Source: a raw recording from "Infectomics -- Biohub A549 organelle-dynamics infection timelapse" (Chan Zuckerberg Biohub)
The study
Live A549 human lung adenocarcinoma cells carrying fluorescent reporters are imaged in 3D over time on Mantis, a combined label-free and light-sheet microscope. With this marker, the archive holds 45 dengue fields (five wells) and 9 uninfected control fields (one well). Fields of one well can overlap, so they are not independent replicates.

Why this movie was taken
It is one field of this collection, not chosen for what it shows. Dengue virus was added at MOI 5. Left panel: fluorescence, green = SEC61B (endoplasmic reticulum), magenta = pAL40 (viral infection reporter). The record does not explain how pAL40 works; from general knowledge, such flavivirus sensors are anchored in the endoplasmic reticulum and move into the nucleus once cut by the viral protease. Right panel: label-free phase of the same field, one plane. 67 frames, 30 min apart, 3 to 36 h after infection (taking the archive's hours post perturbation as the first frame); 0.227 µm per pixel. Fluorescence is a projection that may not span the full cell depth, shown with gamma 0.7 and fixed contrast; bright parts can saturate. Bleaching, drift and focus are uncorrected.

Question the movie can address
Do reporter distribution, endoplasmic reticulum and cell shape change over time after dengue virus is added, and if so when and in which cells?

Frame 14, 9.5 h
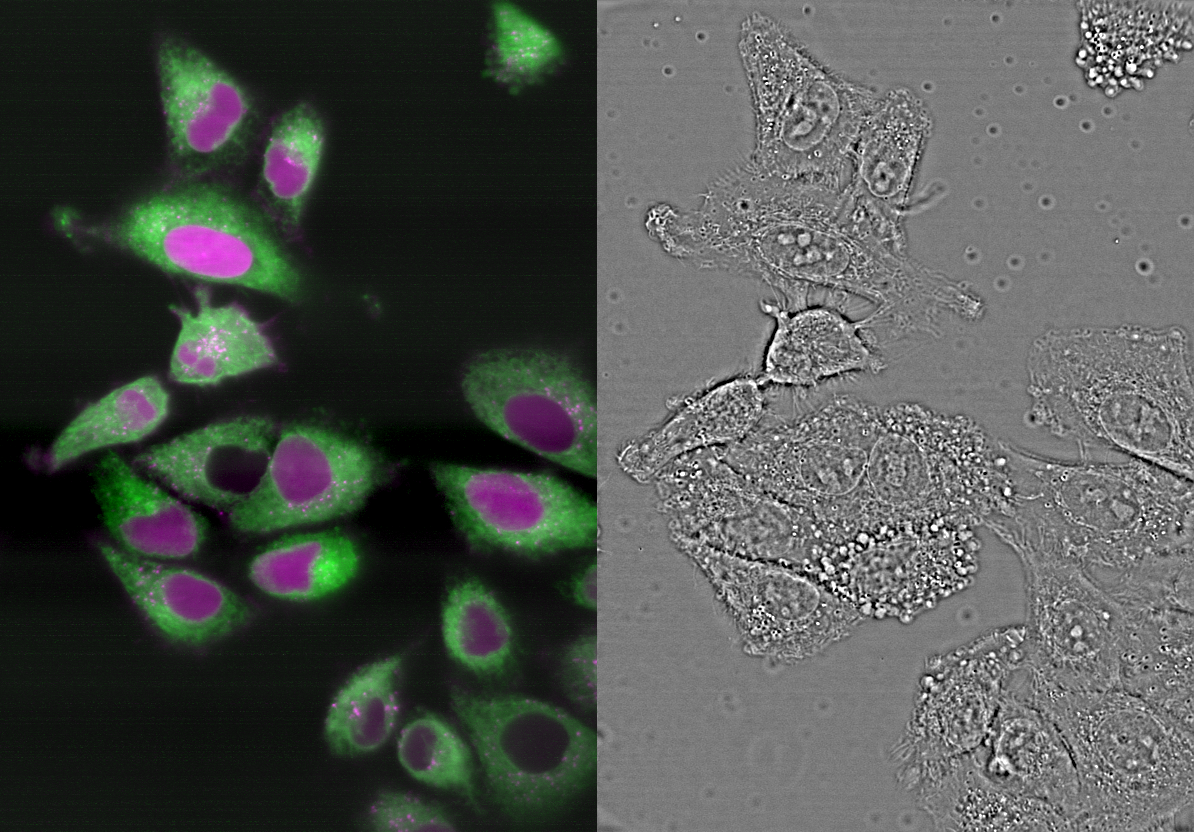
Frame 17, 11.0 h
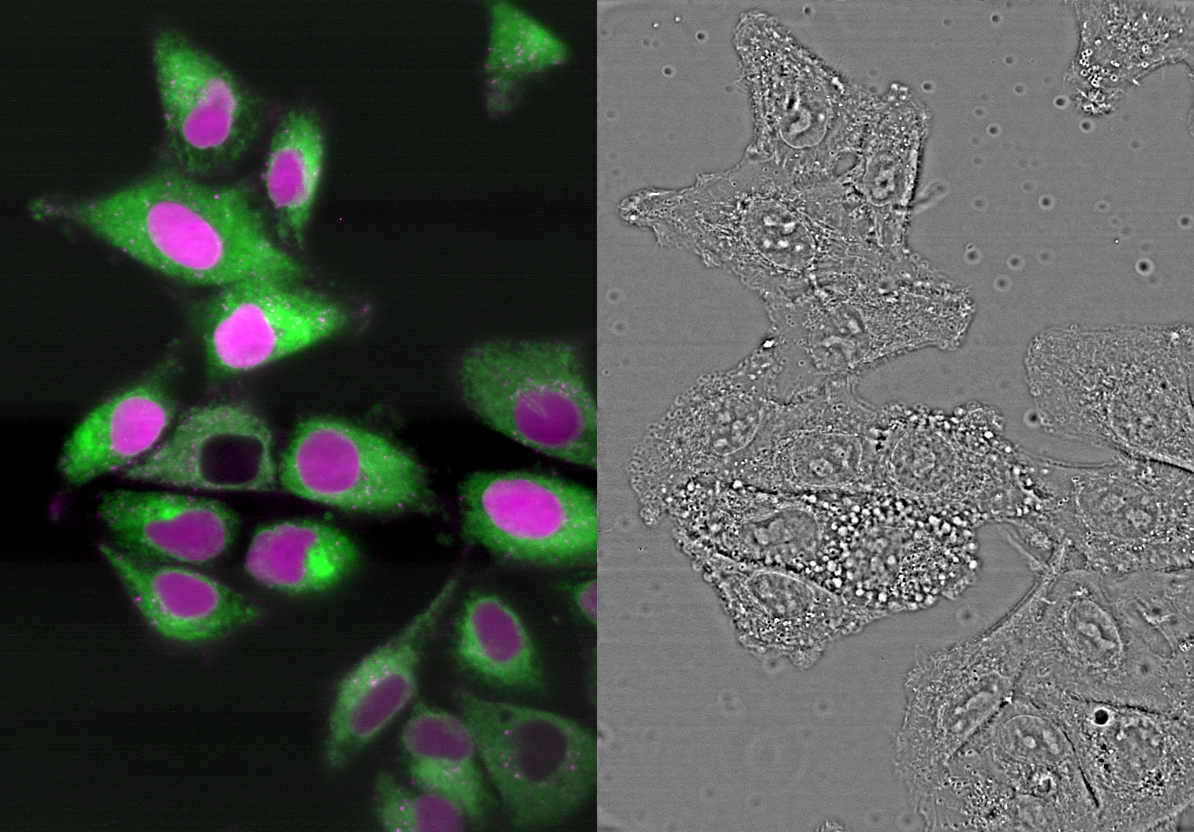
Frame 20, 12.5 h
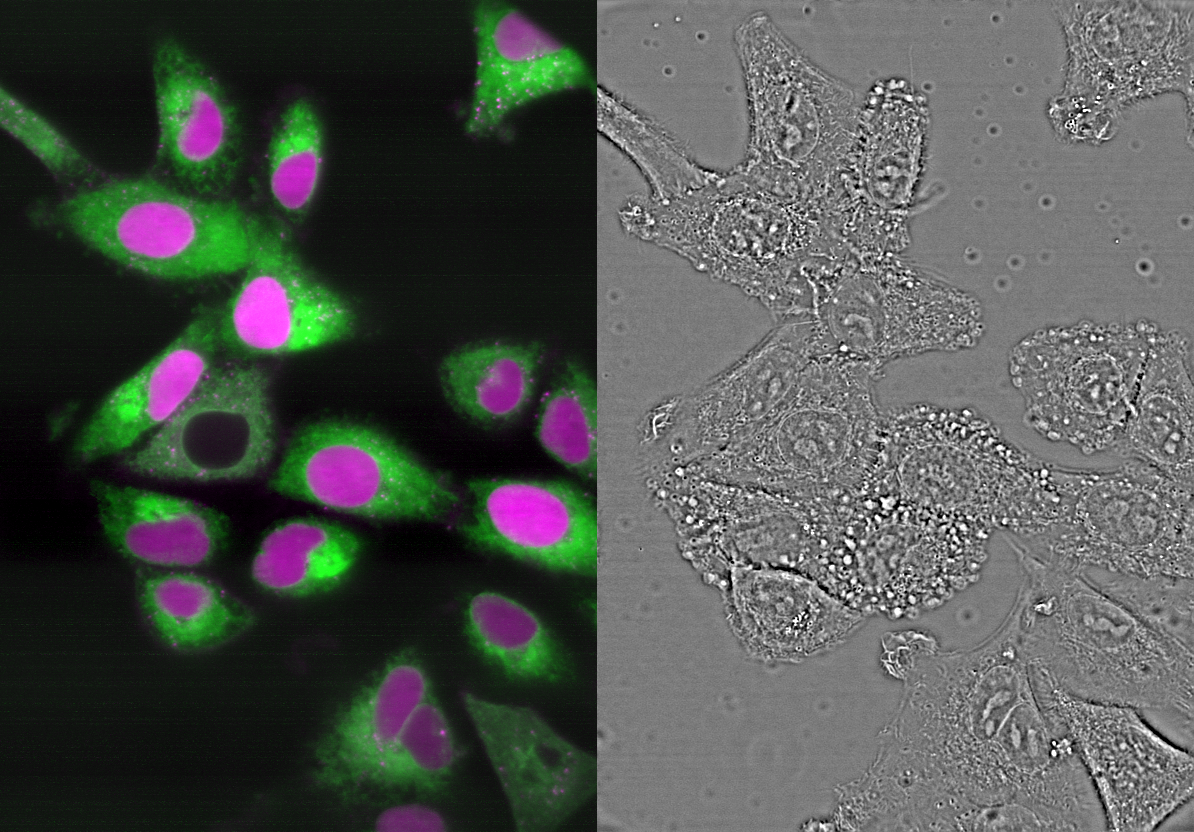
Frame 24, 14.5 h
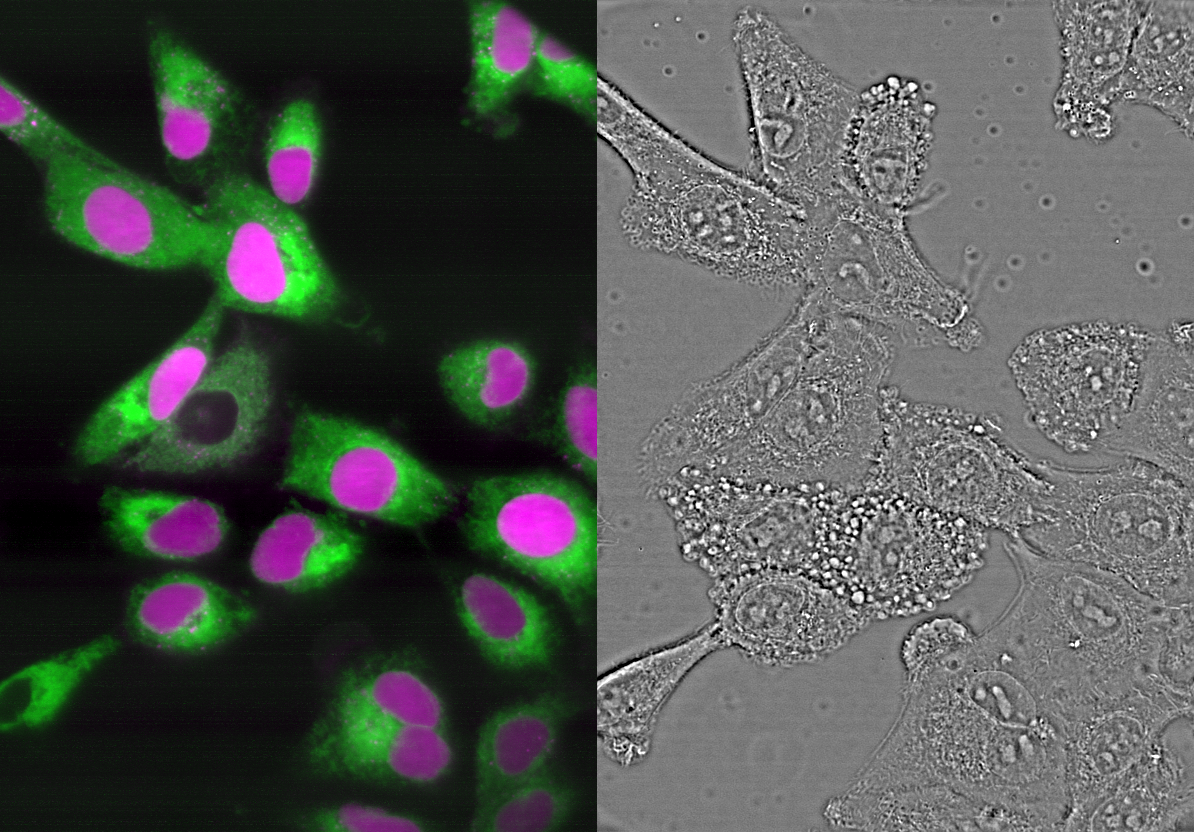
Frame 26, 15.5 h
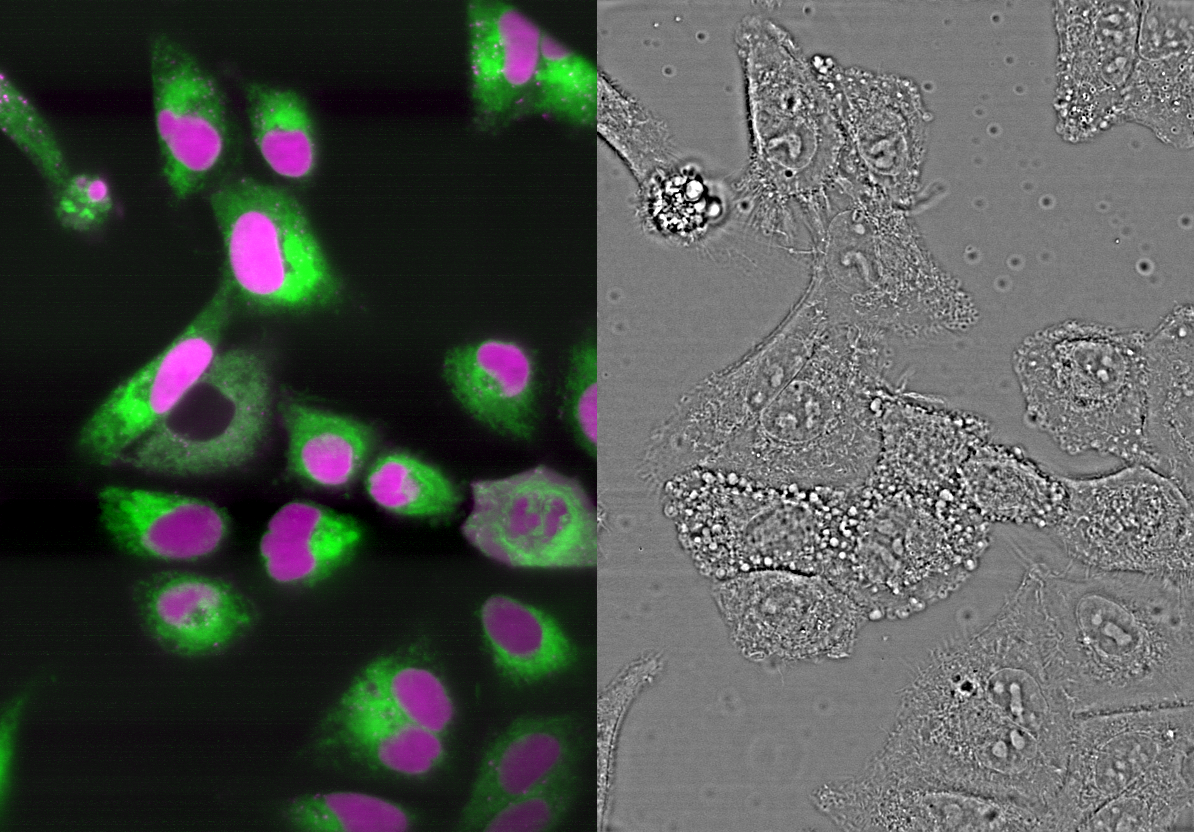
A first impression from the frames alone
Overall SEC61B brightness seems to rise with nuclear pAL40 and stays low in the cell that excludes it. Seen: at 3 to 5 h the dark cell and its neighbours have similar SEC61B. By about 10.5 h most positive cells are clearly brighter throughout the cytoplasm, whereas the dark lineage stays dim and finely textured to 36 h, as does the lower-right negative cell around 12 h. The notes follow dense masses, not this whole-cell difference. Inference: infected cells may expand their ER, stabilise the tagged protein or activate the transgene promoter. Loss of the pAL40 haze also makes SEC61B look purer in the overlay, and flat spread cells look dimmer in projection.

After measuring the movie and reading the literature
Infected cells look greener; average brightness barely changes
When dengue-infected cells send their infection reporter into the nucleus, their endoplasmic reticulum looks greener in all 39 cells measured because the magenta over it fades, while its own signal rose in only 13 of those 39, with any real gain confined mostly to bright patches.

First, the limits. Total SEC61B per cell was not measured: raw volumes, a blot and a second endoplasmic reticulum (ER) marker are missing. A projection with fixed contrast, shadow bands, saturation and a general loss of signal could itself produce part of what was seen.

The contrast with the dark lineage is visible for a time. At 3-5 h 4 of 11 other cells were brighter than that cell; at 10-12.5 h 11 of 14 positive cells were. By 31-36 h only 9 of 21 were, so it does not persist. The gap opened because the dark cell fell to 0.61 of its start, as uninfected cells do (0.56-0.94); 5 of 6 cells already positive by then fell too. The second dark cell was dim from the first frame.

Does SEC61B rise as pAL40 enters the nucleus? Cells were followed across that moment in four dengue fields. In absolute terms, the ring of cytoplasm round the nucleus brightened in 18 of 40 cells, median factor 0.97. A uniform 15% rise would have been detected. Against uninfected cells the answer is mixed. In this movie 9 of 11 cells lie above the control trend, by 11%; over all fields 22 of 40 do, by 2%, and one field falls. The wider cell-zone mean declines less than in controls (0.97 against 0.89, p=0.018), and so do the brightest pixels (1.06 against 0.88, p=0.0007). Without the brightest tenth the difference is no longer significant (p=0.13). A gain of about 10% therefore cannot be excluded, but mild cell thickening could also give it.

Why the striking look? Before onset pAL40 shares the ER and turns green to grey-white. As it leaves, green-minus-red contrast rose in 39 of 39 cells, against 6 of 21 uninfected tracks, though green itself rose in only 13 of 39. SEC61B also became more concentrated in 30 of 39 cells, with masses visible beside the nucleus.

The archive has no paper. A live dengue study with a similar reporter already plots perinuclear ER intensity rising with nuclear reporter (PMC9640912). Others describe ER gathered into perinuclear clusters (PMC10754076) or local concentration without more protein (PMC3366941). These fit redistribution; that these masses are viral replication sites is untested.

Conclusion: the purer colour is shown, redistribution is supported, and a whole-cell SEC61B rise is not established. Synthesis, stability and promoter effects are untested.

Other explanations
1) Small real gain in SEC61B (ER expansion, stabilisation, promoter), about 15-20%: for, the control-relative numbers above and 3-21 h population medians (dengue x0.73-0.95, control x0.56-0.58, computed); against, ring mean up in only 22/40 after normalisation, summed signal in 18/40, B3 falls (x0.85), and the effect weakens without the brightest tenth. 2) Late retention: 12.5-31.5 h positives x0.93-0.99 (n=42), controls x0.72-0.78 (n=6), p 0.08-0.3: not excluded. 3) Dark cells losing more: dengue wells ring x0.70 (n=7) vs positives x0.80 (n=18), p=0.025 among many tests; uninfected cells x0.80 (n=9), equal to positives. 4) Cell thickening: cell-zone area x0.91 of control at +3 to 5 h would raise projected intensity by about the size of the possible gain, without new protein. 5) Saturation: up to 0.6% of pixels clip, in the masses, so their gain may be underestimated. 6) Light-sheet shadow bands cross the dark lineage's region.

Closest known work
Nearest: PMC9640912 (opened, passages): ER marker plus protease-translocation reporter, live dengue infection (U2OS, MOI 10). Nuclear reporter from about 8 h; perinuclear ER intensity rises in infected (n=14) but not mock (n=12) cells and correlates with nuclear reporter (Fig. 8 caption). Same question and timing (here median onset 9.5-12 h). Differs: A549, SEC61B, and the rise here is not in the ring mean but in the brightest pixels relative to controls. PMC10754076 (opened, passages): Zika gathers ER into perinuclear clusters while the network becomes sparser; matches redistribution. PMC3366941 (opened, passages): dengue raises local ER-chaperone fluorescence by relocation, GRP78 protein unchanged. PMC5850402: seen in search only. Left as new: only a caution that the overlay exaggerates the rise when the reporter shares the ER.

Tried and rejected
Field-level mean and integral: confounded by area and cell number. First segmentation missed dark nuclei; replaced in a check. Population medians: cell composition changes, so same-cell ratios were preferred. Control values in a check rested on 5 tracks of one field at one pseudo-onset; replaced in a check by 21 tracks of two fields, which changed the control top share from x0.93 to x1.01 and exposed the control-relative differences in mean and p90. Whole lineages through division were not followed. Tests are uncorrected for multiplicity; cells of a field are not independent.

